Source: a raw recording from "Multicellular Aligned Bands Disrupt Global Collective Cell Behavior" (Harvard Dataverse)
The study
The authors confine primary pig aortic valve interstitial cells to microcontact-printed circular collagen islands on soft (about 20 kPa) polyacrylamide gels and follow how the cell groups behave over days in culture. Other experiments in the archive use shorter-interval time-lapse or calcium depletion.

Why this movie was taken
It is one of many untreated islands imaged about daily. In this series 2-1 and 2-2 are two islands from one camera field, not two dishes. Cell type is inferred from the paper. Standard medium (DMEM, 10% FBS), changed every 48 h. Grey is 10x phase contrast; there is no fluorescent marker, and a caspase dye added before imaging is not shown. The island is nominally 400 µm across, about 1 µm per pixel (inferred). Four frames: culture days 1, 2, 3 and 4, at 0.0, 27.5, 50.8 and 80.1 h; day 1 is about 24 h after seeding. Single cells cannot be followed between frames. The island was relocated each day, so focus, contrast and position vary; black margin is outside the camera field. Each frame was divided by its smoothed background, then shown at one fixed contrast. The bright curved feature at the upper edge is not identified in the record.

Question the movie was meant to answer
How do the number, shape and arrangement of cells on an untreated circular island compare from day to day?

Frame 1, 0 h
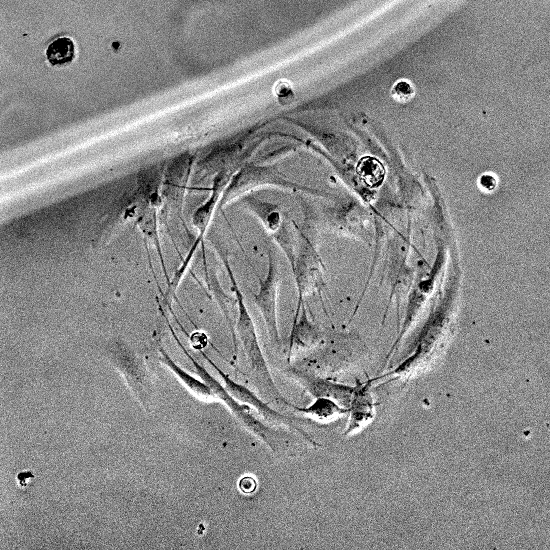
Valve interstitial cells are the fibroblast-like cells that maintain the aortic valve's collagen matrix. They grip collagen through integrins and pull on it with actomyosin, and in other work stiff substrates, tension and TGF-β push them toward a contractile myofibroblast state. Here collagen is printed only as a disc on soft gel, so adhesion should largely stop at a circular boundary while the cells can still deform what lies beneath. The daily images ask whether such a group fills in, aligns, contracts or loses cells when left untreated.

About a day after seeding, the cells have attached and spread but have not formed a closed layer. Long, thin spindles with tapering processes cross one another in the interior, leaving bare gaps between them. On the right, flattened cells bend along a smooth arc that fits the printed edge, so the boundary probably already guides their orientation there, because protrusions that leave the collagen find little foothold. On the left the group is narrower than the nominal 400 µm disc, so thick cells at its lower left may not mark the collagen edge, and a faint elongated shape beyond them could be a flat cell on the same disc. The remaining objects away from the group are mostly small and rounded, as expected for unattached cells or debris. Rounded bodies among the spindles could be dying, dividing or loosely attached cells; shape alone cannot decide. Overlap and the unidentified band across one edge make any cell count approximate, and contractile force is not measured here.

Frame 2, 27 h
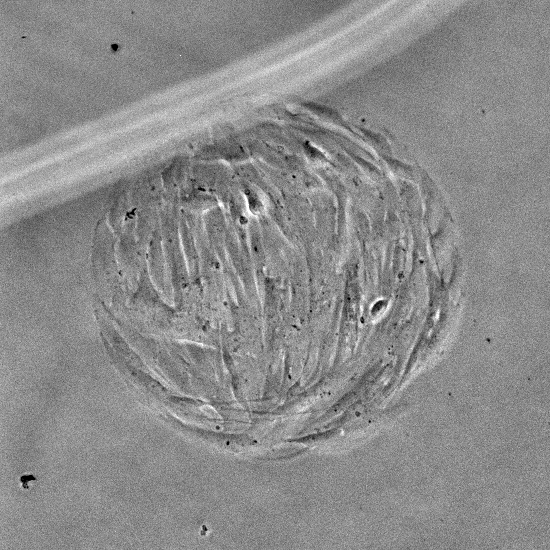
Over 27 h the cells have filled the collagen disc, turning a loose network into a nearly continuous layer about 370 µm across. Flattened cells now occupy most of the bare gaps and the previously empty collagen on the left side. Proliferation, further spreading and late attachment could each contribute; daily frames cannot separate them, but division is probably important in 10% serum. Fainter cell outlines fit flatter, crowded cells, although focus also differs.

Two arrangements now coexist: interior cells lie roughly parallel, whereas rim cells run around the circumference. Elongated cells probably align by contact with neighbours, while the poorly adhesive surroundings turn the outermost ones along the edge, as 3T3 fibroblasts do on circular prints (PMC8478414). The layer reaches the boundary nearly all round, with no obvious hole or inward retraction. Two refractile cells could be dividing or losing adhesion. Loose round bodies are gone, perhaps washed away.

On the lower left the cell front has advanced about 40 µm to reach the printed edge, and cells there now follow the rim as closely as elsewhere.

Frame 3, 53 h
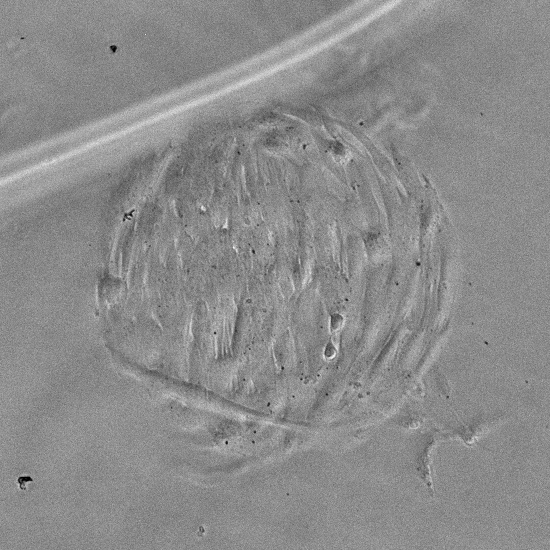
The layer has stayed nearly confluent, but it no longer holds its circular edge everywhere. On the lower left, a thick, almost straight band now cuts across where cells curved along the rim, lying up to about 45 µm inside the old boundary, and the upper-left margin has moved inward by 15 to 20 µm relative to debris that stayed put. The band is probably the layer's new free edge, a bundle of cells pulled taut between firmer attachments as actomyosin tension outgrows local adhesion; tension itself is not measured. Blurred material beyond it, reaching about 35 µm outside the old boundary, is probably a lifted or folded flap of rim or cells at another height. Gel displaced sideways is less likely, because specks on the substrate there have moved only a few micrometres. More out-of-focus curled material lies off the upper right.

Interior cells remain roughly parallel, with faint outlines that fit a flat, crowded sheet. Two rounded cells joined by a thin bridge suggest a recent division, although neighbours losing adhesion could look similar.

At the lower right, branched, spindly cells now extend some 50 to 80 µm off the disc, so the gel around the print is not wholly without foothold. Secreted matrix, adsorbed serum proteins or support from island cells might hold them.

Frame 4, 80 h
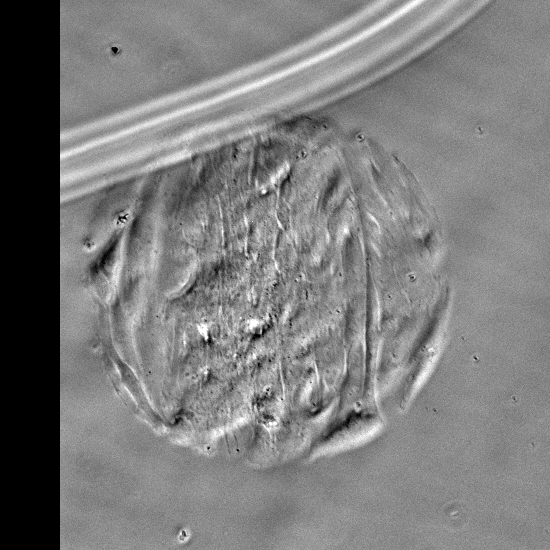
The crowded layer has become uneven in thickness and, at one place on its lower edge, has pulled back from the rim. Thick cords now run through the left and right interior along the earlier cell alignment, ridges cross it, and bulky rim pieces stand out on the lower right. Continued proliferation and matrix deposition probably let cells overlap, while actomyosin tension gathers them into bundles or wrinkles the sheet; sharper focus exaggerates this relief.

Along the lower margin the thick layer ends in a steep edge about 35 to 50 µm inside the old boundary. Straight, thin strands cross the smooth bay, roughly along the cell axis, and look like retraction fibres, the adherent threads a withdrawing edge leaves behind. Smoother patches beside the cords could be very flat cells, thinned layer or bare substrate. The granular centre, with refractile clumps, could be piled cells, matrix or dying material, so cell death and number remain unresolved.

Relative to persistent debris, the left and right margins remain close to the old boundary. The straight lower-left band is gone and cells again reach a rounded edge over most of that side, so it relaxed, detached or was refilled there. The bay lies where the band had stood farthest inward, so part of that withdrawal may have persisted, or the edge may have opened again. The branched cells off the lower right are also gone, through retraction, detachment or wash-off, so that foothold was not durable.

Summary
Valve interstitial cells grip the printed collagen, pull with actomyosin and take direction from neighbours and the adhesive boundary. At 0 h, spindles crossed a partly bare disc, with some bending along its right edge. By 27 h, a nearly continuous layer covered it, with roughly parallel interior cells and circumferential rim cells. Division, spreading and late attachment could all have contributed. At 53 h, coverage remained high, but a straight, probably taut band lay up to about 45 µm inside the lower-left rim, blurred material, probably a lifted flap, lay beyond it, and branched cells occupied nominally non-adhesive gel off the lower right. By 80 h, that band and those cells were gone and cells again reached most of the circular edge, but a small bay, 35 to 50 µm deep and crossed by strands resembling retraction fibres, opened the lower margin. Cords, transverse ridges and bulky rim pieces made the layer uneven, probably through crowding, matrix deposition and tension. The group therefore filled its territory, then began to reorganize, thicken unevenly and lose its hold locally, without wholesale retraction. Force, matrix and death were not measured.

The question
Partly answered. Arrangement is clearest: a sparse, crossing network (0 h) became a parallel interior with a circumferential rim (27 h), which lost its curve at the lower left (53 h), then a corded, ridged layer keeping much of its interior axis but with a local bay (80 h). Shape is partly readable: long spindles at 0 h, mostly flatter, crowded elongated cells at 27 and 53 h, and poorly resolved cells at 80 h. Coverage rose strongly from 0 to 27 h, and cell number probably rose too. Overlap, changing focus and the band hiding part of the upper edge prevent reliable counts, especially later. Three other untreated islands checked for comparison followed a similar course and had open bays by 80 h, larger than this one, so local loss of the rim is not peculiar to this island, although four islands do not give its frequency.

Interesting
1. Interior cells kept roughly the same axis from 27 to 80 h, turning by perhaps 20°, although a circle favours none. Early spindles already leaned that way, weakly, at 0 h, and in the three other islands the axis at 0 h lay within about 15° of that at 80 h, yet differed from island to island. This favours local seeding and contact guidance over a shared external cue, if the dish kept its orientation. I am fairly confident of the axis, less of its origin. Test: short-interval nuclear tracking, with islands seeded at different densities.

2. The 53 h band disappeared, but at 80 h a bay lay where the band had stood farthest inward. Part of the withdrawn edge may have persisted while the rest was refilled, or the rim may have detached twice. I am confident of both shapes, unsure of the link. Test: hourly imaging with actin and adhesion reporters, gel-bead traction measurements and mild myosin inhibition.

3. Ridges crossed the cords at 80 h while the left and right margins stayed close to the old boundary. The sheet may have buckled or formed a second, differently oriented layer, with only local shortening; I hold this with low confidence because focus affects relief. Test: confocal stacks of actin, nuclei and collagen, with embedded beads to detect gel deformation.

